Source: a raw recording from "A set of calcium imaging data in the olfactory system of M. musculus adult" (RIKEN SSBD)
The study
Two-photon GCaMP imaging in living adult mice of olfactory sensory neurons and of mitral/tufted cell dendrites in olfactory bulb glomeruli, under controlled nasal airflow. Series vary airflow rate, odor, dilution, and periodic versus continuous airflow.

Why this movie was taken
It is one trial of many, not chosen for what it shows, and may be uneventful. Mitral/tufted cells (dendrites in glomeruli, inferred) express GCaMP (variant not recorded), brighter when calcium rises. Odor: guaiacol 1:1000; airflow: one artificial sniff per 0.6 s (both inferred from labels). Stimulus times are not recorded; odor onset at about 54 s is inferred from other trials of the series. Both panels show the same 509 x 24 µm strip. Top: fluorescence, gray, lightly smoothed. Bottom: dF/F against the mean of 47-52 s: black no change, red +30%, yellow +80%, white +150% or more, blue -25%, cyan -50%. The 207 frames, 0.106 s apart, each average 3 scans and cover 47.0-68.8 s of a 76 s recording. The dF/F is blurred (4 µm), detector offset is not subtracted, and motion and bleaching are uncorrected.

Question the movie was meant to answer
Does mitral/tufted calcium along this strip change with the periodic airflow or the odor, and if so where, when and in which direction?

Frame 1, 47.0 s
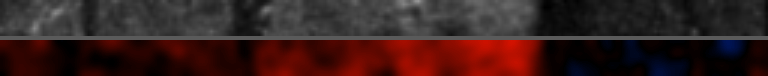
Mitral and tufted cells send their apical dendrites into olfactory bulb glomeruli, where their tufts receive glutamate from the axons of sensory neurons that share one odorant receptor. Periglomerular and short-axon cells shape that input, so each glomerulus acts as a semi-independent channel. GCaMP in the tufts reports calcium entering through glutamate receptors and voltage-gated channels. In other work, sensory input to glomeruli locks to sniffing (PMC7378796), and airflow alone can drive this pathway because many sensory neurons respond weakly to mechanical stimulation as well as to odorants. Here an artificial sniff every 0.6 s should deliver rhythmic drive, with guaiacol added later, at about 54 s if the inferred onset is right.

The strip crosses bright, finely textured neuropil, probably tufts of two or three glomeruli separated by narrow dark gaps, and ends in a dim stretch that may be poorly labelled or interglomerular tissue. Before odor, calcium is already uneven: the broad central neuropil sits about 10% above its own 47-52 s mean on the side facing the gap and about 20-25% above it beside the dim stretch, while the neuropil on the other side of the gap is only slightly raised and the dim stretch is near baseline. The central tufts may be at the peak of a sniff-locked or spontaneous calcium rise, but a single frame cannot separate that from slow drift or movement.

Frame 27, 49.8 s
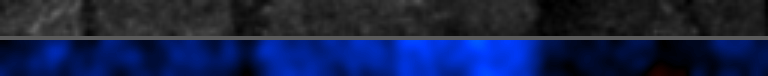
The central tufts are cycling between calcium highs and lows before odor arrives, probably following the airflow. They stand well above their mean at 47.0 and 48.8 s, three sniff periods apart, and below it at 47.4, 48.0 and 49.8 s, again whole multiples of 0.6 s apart. This repeated timing rules out slow drift as the main cause of the raised signal in the first note. Since the reference averages over the rhythm, the lows probably mark calcium clearance and GCaMP decay between bursts of input, not necessarily inhibition.

The swing is largest beside the dim stretch and stops sharply at its border; neuropil across the gap follows weakly. Tissue texture stays in place, so calcium explains this better than sideways movement, though small axial motion remains possible. A step in the depth of the lows within the central neuropil hints at two adjoining glomeruli, with differently strong airflow-driven sensory input.

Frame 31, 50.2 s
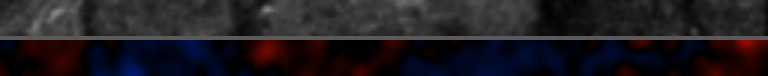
Each glomerulus runs through its own calcium rise within a single cycle, and the rises are staggered. From the shared low at 49.8 s, the neuropil between the two dark gaps rises first, above its mean by 49.9 s. The tufts beside the dim stretch peak at about 50.0-50.1 s, while the other half of the central neuropil and the tissue beyond the first gap cross their means only around 50.0 s. The far end of the dim stretch joins this late group, reaching about 10% at 50.1 s, so it too probably contains tufts that weakly follow the airflow. By 50.2 s the early neuropil is below its mean again, while the late regions are still near or slightly above theirs. Across the gap, the neuropil is therefore an early follower rather than merely a weak one, although its lead is less than 0.1 s.

The sharp lag supports two adjoining central glomeruli. Different sensory-neuron latencies or periglomerular inhibition could probably set each glomerulus's phase. A bright spot emerges at the gap edge, so some axial motion may contribute, though uniform movement would not produce this stagger.

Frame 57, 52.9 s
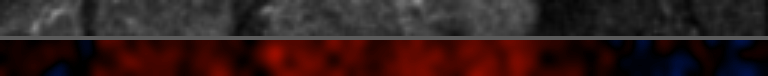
One glomerulus now breaks away from the shared rhythm for two sniffs. All the tufts in the central neuropil fall together at 51.6 s, deepest beside the dim stretch, and rise again on time, but the half bordering the gap overshoots. Its calcium reaches about 30% above its mean at 51.9 s, falls back below the mean by 52.2 s, and reaches about 33% at 52.5 s, two to three times its usual crest. Its neighbour makes its ordinary crests of 16-18% slightly earlier in both sniffs and is already just below its mean at 52.0 s. The abrupt boundary makes two adjoining glomeruli much more likely and argues against bulk motion.

The surges keep the late phase of this glomerulus seen at 50.2 s, so it still follows the airflow but with a larger response. Stronger sensory input or a regenerative burst among its coupled mitral and tufted cells could probably explain that. By 52.9 s both halves are rising together, each about 10% above its mean, so the imbalance has not persisted.

This precedes the inferred odor onset, suggesting sniff-to-sniff variability, although earlier odor arrival remains possible. The bright gap-edge spot brightens with this glomerulus, making calcium likelier than the axial motion suggested earlier.

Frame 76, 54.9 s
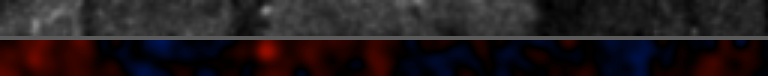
The glomerulus bordering the gap bursts again, so its earlier surges were not a one-off. The central tufts keep cycling: raised at 52.9 s, low at 53.2 s, raised at 53.6 s with the glomerulus beside the dim stretch then the stronger, and low at 54.0 s. At 54.2-54.3 s the gap-side glomerulus reaches about 23% above its mean, half as much again as its ordinary larger crests, with its edge spot near 30%, while its neighbour makes its ordinary crest of nearly 20%. The shared trough beforehand is no deeper than those that precede ordinary crests, so rebound from stronger inhibition is not needed; variable sensory input or regenerative dendritic firing fits as well.

The neuropil between the gaps is near its mean at 54.0 and 54.6 s while the central tufts are low, supporting its phase lead. The far end of the dim stretch rises about 10% with the 54.3 s surge.

The central tufts are below their mean at 54.6 s, crest at 54.8 s and are near the mean again at 54.9 s. Nothing stays elevated past the inferred onset, so no odor response is yet distinguishable from airflow; guaiacol may be delayed or drive these glomeruli weakly.

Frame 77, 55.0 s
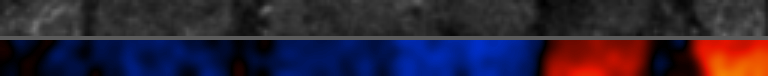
Two glomeruli that had barely followed the airflow switch on together, making this the first good candidate for an odor response. Calcium in the dim stretch jumps within about 0.1 s, from near its mean to roughly 20% above it beside the central tufts and 40-50% at the far end, with a dark gap between them that barely changes. This corrects the first note's suggestion of interglomerular tissue: the stretch contains mitral and tufted dendrites in two glomeruli, probably dim because their resting calcium or labelling is low.

About 1 s after the inferred onset, guaiacol probably reaches their sensory neurons, whose synchronous glutamate release depolarizes the tufts.

The central tufts fall to about 8% below their mean on the gap side and 15% beside the newly active glomerulus, and the edge spot loses its excess. A trough is due at this point in the cycle, so this is probably the ordinary one, although lateral inhibition through short-axon and periglomerular cells may contribute. The sharp borders argue against uniform motion; recurrence on later sniffs would strengthen the odor reading.

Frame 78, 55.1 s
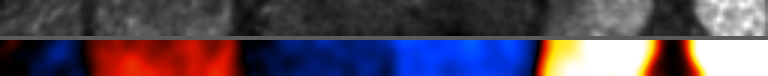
Guaiacol probably now drives the two formerly dim glomeruli strongly: within about 0.1 s, calcium in most of both tufts climbs from tens of percent to at least 150% above their means. Raw GCaMP fluorescence there now exceeds that in the central tufts, so the rise is not just a small change over a low baseline. This favors low resting calcium over poor labelling as the cause of their dimness. Their rounded borders sharpen while the gap between them barely changes, which motion would not explain. Synchronous sensory input, probably amplified by mitral and tufted cell coupling and spiking, could produce so steep a rise.

The neuropil between the first two gaps also rises, to about 30% above its mean; this may be its early sniff phase or a weaker odor response. The central tufts stay low, deepest beside the activated pair. A trough is due about now and was deepest there before odor, so lateral inhibition remains unproven.

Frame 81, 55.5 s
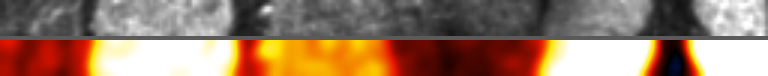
Guaiacol now probably recruits a third glomerulus: calcium in the neuropil between the first two gaps climbs from about 25-30% above its mean to about 150% by 55.4 s, far beyond its airflow-driven swings, and holds there at 55.5 s. This favors a true odor response over the early sniff phase considered earlier. It trails the first pair by only about 0.1 s, perhaps because its receptor binds guaiacol less strongly and its sensory neurons reach threshold later within the same sniff.

The gap-side central glomerulus follows, from about 10% below its mean to about 60%, with the edge spot similar. That is some four times its ordinary crest and nearly twice its largest earlier surge, so odor may add to airflow drive, though its history of surges leaves the cause open. The outermost tufts beyond the first gap rise to about 20%, twice their usual crest.

The neighbour beside the first pair recovers from about 25% below its mean to just over 10% above, a slightly late and small crest, although the first pair stays strongly active. That weakens sustained lateral inhibition as the cause of the trough and favors the ordinary sniff cycle.

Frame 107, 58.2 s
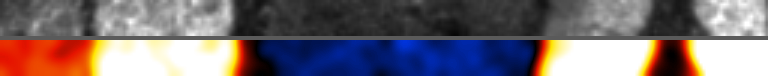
Guaiacol-driven input now arrives as one burst per sniff. Calcium in the third glomerulus crests near 150% above its mean every 0.6 s, at 55.9, 56.5, 57.1, 57.7 and again by 58.2 s, and falls between crests to about 70% at 55.7 s, 60% at 56.2 s and 50% at 56.8 and 57.5 s. Its partner beside the central tufts dips and recovers in step, while the end glomerulus stays saturated in dF/F but loses roughly 40% of its raw fluorescence between crests. Each sniff thus probably renews glutamate release after partial calcium clearance.

The outermost tufts beyond the first gap climb more slowly, from about 20% to 35-40%, and their small crests come while the third glomerulus is lowest, so scattered light is an unlikely cause.

The gap-side glomerulus loses its surge within about 0.4 s, crests again above 20% at 56.0 and 56.6 s, then manages only 5-7%. Its neighbour's crests shrink sniff by sniff, from about 10% at 56.1 s to the mean at 57.9 s, with a smaller swing and a slight delay. Lateral inhibition could cause this; so could weaker sensory input, since in other work suppressed mitral and tufted calcium nearly always accompanied reduced glutamate (PMC8059884).

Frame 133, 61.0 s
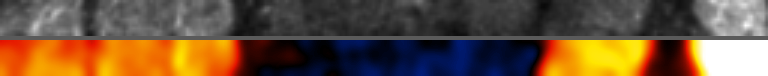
The guaiacol-activated glomeruli keep firing once per sniff, with only mild adaptation about 6 s after they switched on. The third glomerulus crests near 150% above its mean at 58.3, 58.9, 59.5, 60.1 and 60.7 s and falls to about 40-55% between, with 61.0 s catching the next fall. Each sniff thus seems to renew glutamate release before calcium clears. Its partner follows and the end glomerulus pulses in raw fluorescence while saturated in dF/F; raw crests are only about 5-20% below the first ones. The outermost tufts creep up from about 35% to 50%, supporting a separate, slower response.

The gap-side central glomerulus keeps its pre-odor timing, with weak crests of about 3-12%. Its neighbour no longer does: it stays below its mean throughout the cycle, with about a third of its former swing, and crests about 0.1 s later than before, while the third glomerulus now bursts slightly earlier. Two channels that used to peak almost together are therefore out of step. Repeated weak, delayed crests make odor-evoked lateral inhibition or reduced sensory drive plausible, though bleaching or ongoing variability could contribute to the lower level.

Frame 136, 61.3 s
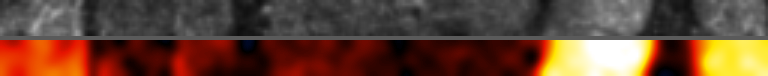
The third glomerulus and the end glomerulus both miss their expected guaiacol burst, while the glomerulus beside the central tufts still takes its own on schedule. From about 60% above its mean at 61.0 s, calcium in the third roughly halves per 0.1 s to about 10% at 61.3 s, although its 0.6 s rhythm predicted another crest now. This looks like GCaMP decay without renewed input. The end one drops out of saturation to about 100%, still falling when it should be rising. Their partner climbs from about 75% to 140% at 61.2 s.

Guaiacol is probably waning or switched off, with some channels losing threshold drive before others; adaptation or local inhibition could also explain the failures. Airflow evidently continues: the central tufts rise on time, from 5-10% below their means to about 10% above by 61.3 s. The glomerulus beside the active pair had not exceeded its mean for several seconds, so its rebound, just as two strong responders fall silent, fits release from odor-linked suppression and argues against bleaching as the reason for its weak crests. The outermost tufts stay about 40% raised, confirming their separate, slower response.

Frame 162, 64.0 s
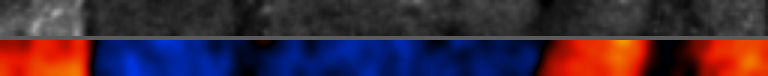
Guaiacol drive now probably fades, and the glomeruli recover at very different rates. The end glomerulus falls to about 75% at 61.5 s, having skipped a sniff, then takes another burst to at least 150% by 61.8 s, followed by shrinking crests of about 110% at 62.8 s, 65% at 63.4 s and 40% at 64.0 s. Its partner declines more smoothly, also reaching about 40%. The end crests come about 0.3 s later in the sniff cycle than the strong bursts did, as expected if residual odor at falling concentration takes longer to bring sensory neurons to threshold; that is a guess. In other work, some glomerular glutamate signals also return slowly after odor ends (PMC8059884).

The third glomerulus instead drops below its mean by 61.7 s and settles 10-15% under it. Its sniff-timed swing shrinks to a few percent, although the central tufts still crest each cycle, about 5-10% above their means at 62.7 s, so airflow continues. Sensory-neuron adaptation, presynaptic inhibition or afterhyperpolarization could probably quiet this channel after strong firing; the abruptness argues against bleaching. The outermost tufts remain about 25-45% raised, outlasting the third's response.

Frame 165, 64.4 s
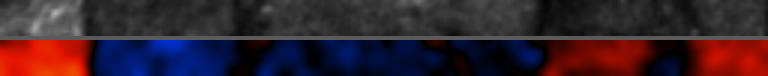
The two strongest guaiacol responders keep losing calcium while the ordinary airflow rhythm goes on. The end glomerulus and its partner fall together from just under 40% above their means to about 20% and 15%, with no new burst. This steep drop follows the small sniff-timed crest at 64.0 s, so it probably shows calcium clearing between weak inputs; the slower average decline since 62.2 s is then a staircase of shrinking responses rather than continuous drive.

The central tufts reach their trough at 64.2 s, about 13-17% below their means, and recover almost to the mean by 64.4 s, the same cycle timing as before odor, so their sensory input still follows each sniff. The third glomerulus stays about 10-14% low with only a trace of its early rise, consistent with continued suppression or adaptation of that channel alone. The outermost tufts hold near 30%, now the highest in the strip, suggesting sustained firing or much slower calcium clearance there.

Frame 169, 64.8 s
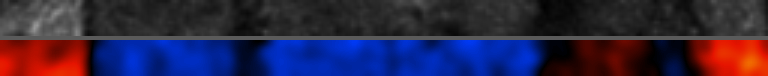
The end glomerulus still receives a sniff-timed input, while its partner barely follows. Calcium in the end tufts turns upward from about 20-25% above the mean to roughly 40% at 64.6-64.7 s, one sniff after its 64.0 s crest and with a larger swing than that one, then eases. The partner flattens near 15%, then slips to under 10%. This fits the stepwise decline proposed in the last note: residual guaiacol, or airflow alone, probably still reaches the more strongly driven channel. The rise is strongest at one spot where a bright process emerges, reaching about 65%, perhaps a single dendrite still firing, though slight axial motion could reveal it too.

The central tufts crest at 64.4-64.5 s, only about to the mean beside the dim stretch and below it on the gap side, then fall together to about 17-20% under. The gap-side glomerulus drops first. The rhythm persists, but with a weak crest, which lingering inhibition or sniff-to-sniff variability could explain. The third glomerulus stays 10-16% low, and the outermost tufts ease from about 34% to 23%.

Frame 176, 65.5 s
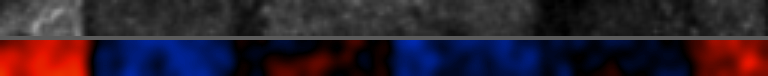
The end glomerulus takes another sniff-timed input while its partner returns to rest, so the two guaiacol responders have now separated. Calcium in the end tufts sinks to about 17% above the mean at 65.0 s, rebounds to roughly 40% at 65.2-65.3 s, 0.6 s after the previous rise, then falls again. Before odor these tufts followed the airflow only weakly, with crests of 10% or less, so residual guaiacol or lasting excitability probably lets each sniff drive them harder. The bright process rises with the whole tuft, favoring calcium over axial motion, though sniff-locked motion remains possible. The partner drifts from about 10% to its mean.

The gap-side central glomerulus crests at about 14% at 65.0 s, its neighbour only near the mean; both trough at 65.3-65.4 s, and the gap-side one leads the next rise by 65.5 s. This recovery weakens bleaching as the reason for its earlier weak crest, leaving sniff-to-sniff variability or fading inhibition. The third glomerulus stays 10-14% low, without a burst, and the outermost tufts remain about 25-30% raised.

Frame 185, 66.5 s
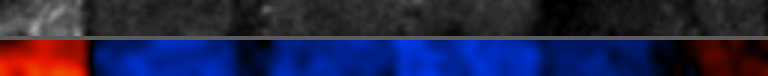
The end glomerulus now fails to renew its sniff-timed response, so guaiacol drive has probably faded there too. Its calcium sinks from about 18% above its mean to 6%, with at most a trace of a rebound near 65.9-66.0 s, when its 0.6 s rhythm predicted one. Its partner slips from its mean to about 10% below.

Airflow still drives the central tufts. The gap-side glomerulus crests about 16% above its mean at 65.6 s, as high as its ordinary crests before odor, and more weakly, about 6%, at 66.3 s, while its neighbour rises in step but only to just below its own mean. By 66.5 s both are low again, about 13% and 18% under.

The third glomerulus stays 10-15% low, and the partner now joins it below the mean. This could be after-response suppression, but bleaching or slight axial motion could contribute. Neither acts uniformly, because the outermost tufts stay about 24-33% raised and the gap-side crests are undiminished. A shallow dip near 66.3 s suggests weak sniff modulation on the outermost tufts' sustained response.

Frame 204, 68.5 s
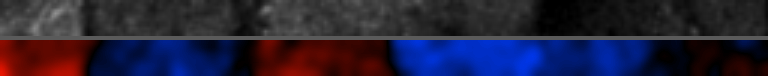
The end glomerulus and the outermost tufts now run down toward rest, while airflow keeps driving the central glomeruli. End-tuft calcium slips from about 6% above its mean to the mean, without a clear sniff-timed burst. The outermost tufts hold crests near 26% until 67.5 s, then ease to about 14% by 68.5 s, so even their sustained response seems to be waning, probably as residual firing fades and calcium clears.

The central tufts trough together at 67.1 and 67.8 s and recover at 66.8, 67.4 and 68.1 s, in the usual cycle phases. By 68.5 s the gap-side glomerulus is about 9% above its mean while its neighbour is still about 18% low. The neighbour's crests now reach only 7-8% below its mean and its troughs deepen to about 25% below, so its whole level is sinking while its sniff-timed swing holds. That points to a falling baseline rather than further loss of sniff-driven input: lower resting calcium, local bleaching or axial drift.

The partner remains about 10-13% low. The third glomerulus rises and falls by only a few percent each sniff, between about 9% and 15% low, and its 8% deficit at 68.5 s falls on one of those crests, so it does not show recovery.

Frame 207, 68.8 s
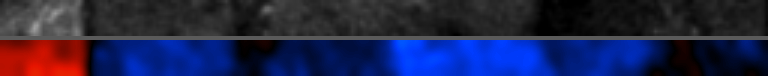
Airflow still drives the two central glomeruli through a sniff cycle as the movie ends, with unequal levels. The gap-side one peaks at 68.6 s, about 13% above its mean, with its edge spot similar, then falls to about 8% below by 68.8 s. Its neighbour rises in step but only to about 11% below its mean before sinking to roughly 23% below. That deficit, 14 s after the inferred odor onset, could be lingering inhibition, lower resting calcium, bleaching or axial drift.

The outermost tufts climb from about 13% to 24% as the central tufts fall, so their low at 68.5-68.6 s was partly a sniff trough; the new level is close to their recent crests, and their sustained response is fading slowly rather than finished.

The third glomerulus touches about 6% low at 68.6 s and returns to 13% low, a small sniff-timed swing. Its partner stays about 13% low and the end glomerulus stays near its mean, with no burst: the strong, probably guaiacol-driven response has ended, while airflow drive persists.

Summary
Olfactory sensory neurons sharing one receptor excite mitral and tufted dendrites within a glomerulus, while local interneurons shape that input. GCaMP reports the resulting dendritic calcium. Before odor (47.0-54.9 s), two adjoining central glomeruli cycled at the 0.6 s sniff period, roughly 15-20% around their means. The third glomerulus, between the two gaps, rose slightly earlier in each cycle, the end glomerulus followed weakly, and the gap-side central one surged to 23-33% at 51.9, 52.5 and 54.3 s.

At 55.0 s two dim glomeruli switched on, reaching about 150% by 55.1 s, and the third followed about 0.1 s later. Guaiacol probably drove all three. They then burst once per sniff, ten times, with little adaptation. At 61.3 s the third and the end glomerulus missed a burst; the third sank below its mean by 61.7 s, while the other two declined from 62.2 s, the end one through shrinking sniff-timed crests until 65.3 s. The outermost tufts rose slowly to about 50% and were still about 15-25% raised at 68.8 s. The central glomeruli kept cycling throughout. The one beside the responders cycled weakly and late during the response, rebounded at 61.4 s, then sank slowly.

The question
The movie answers partly. Airflow-related change is well supported: the central glomeruli rise and fall every 0.6 s before odor (47.0-54.9 s) and still do so at 68.8 s. Without a recorded airflow trace or an airflow-off period, the link to airflow rests on timing.

A large increase begins at 55.0 s in the two dim glomeruli and at about 55.1-55.2 s in the third, with a slower rise in the outermost tufts; 55.1, 58.2 and 61.0 s show it best. Guaiacol is the likely cause, but onset is inferred and this is one trial. Decreases are visible in the central glomerulus beside the responders (58-61 s) and in the third after its response (64.8 s), but their cause is unresolved.

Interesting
First, the third glomerulus stopped bursting at 61.3 s, then stayed about 10-15% below its mean, while its partner burst on time at 61.2 s and the end one skipped a sniff and burst again at 61.8 s. Sensory-neuron adaptation, presynaptic inhibition or afterhyperpolarization could explain this. I am confident of the early stop, less of suppression, since bleaching or axial drift could contribute. Imaging sensory axons and dendrites together, with GABA-B blockade, would help separate these.

Second, the central glomerulus beside the responders lost about two thirds of its swing and crested about 0.1 s late while they fired, then recovered above its mean within half a second of their last full bursts. The recovery argues against bleaching during that period. Lateral inhibition or reduced sensory input could cause it; other work found suppressed dendritic calcium nearly always accompanied by less glutamate (PMC8059884). Glutamate imaging and blank trials would test this.

Third, the outermost tufts rose slowly and outlasted every strong responder. They may have sustained firing, slow calcium clearance or lingering input. The persistence is clear and their texture stays in place, but the cause is a guess. Longer recordings, blank trials and glutamate imaging would help.

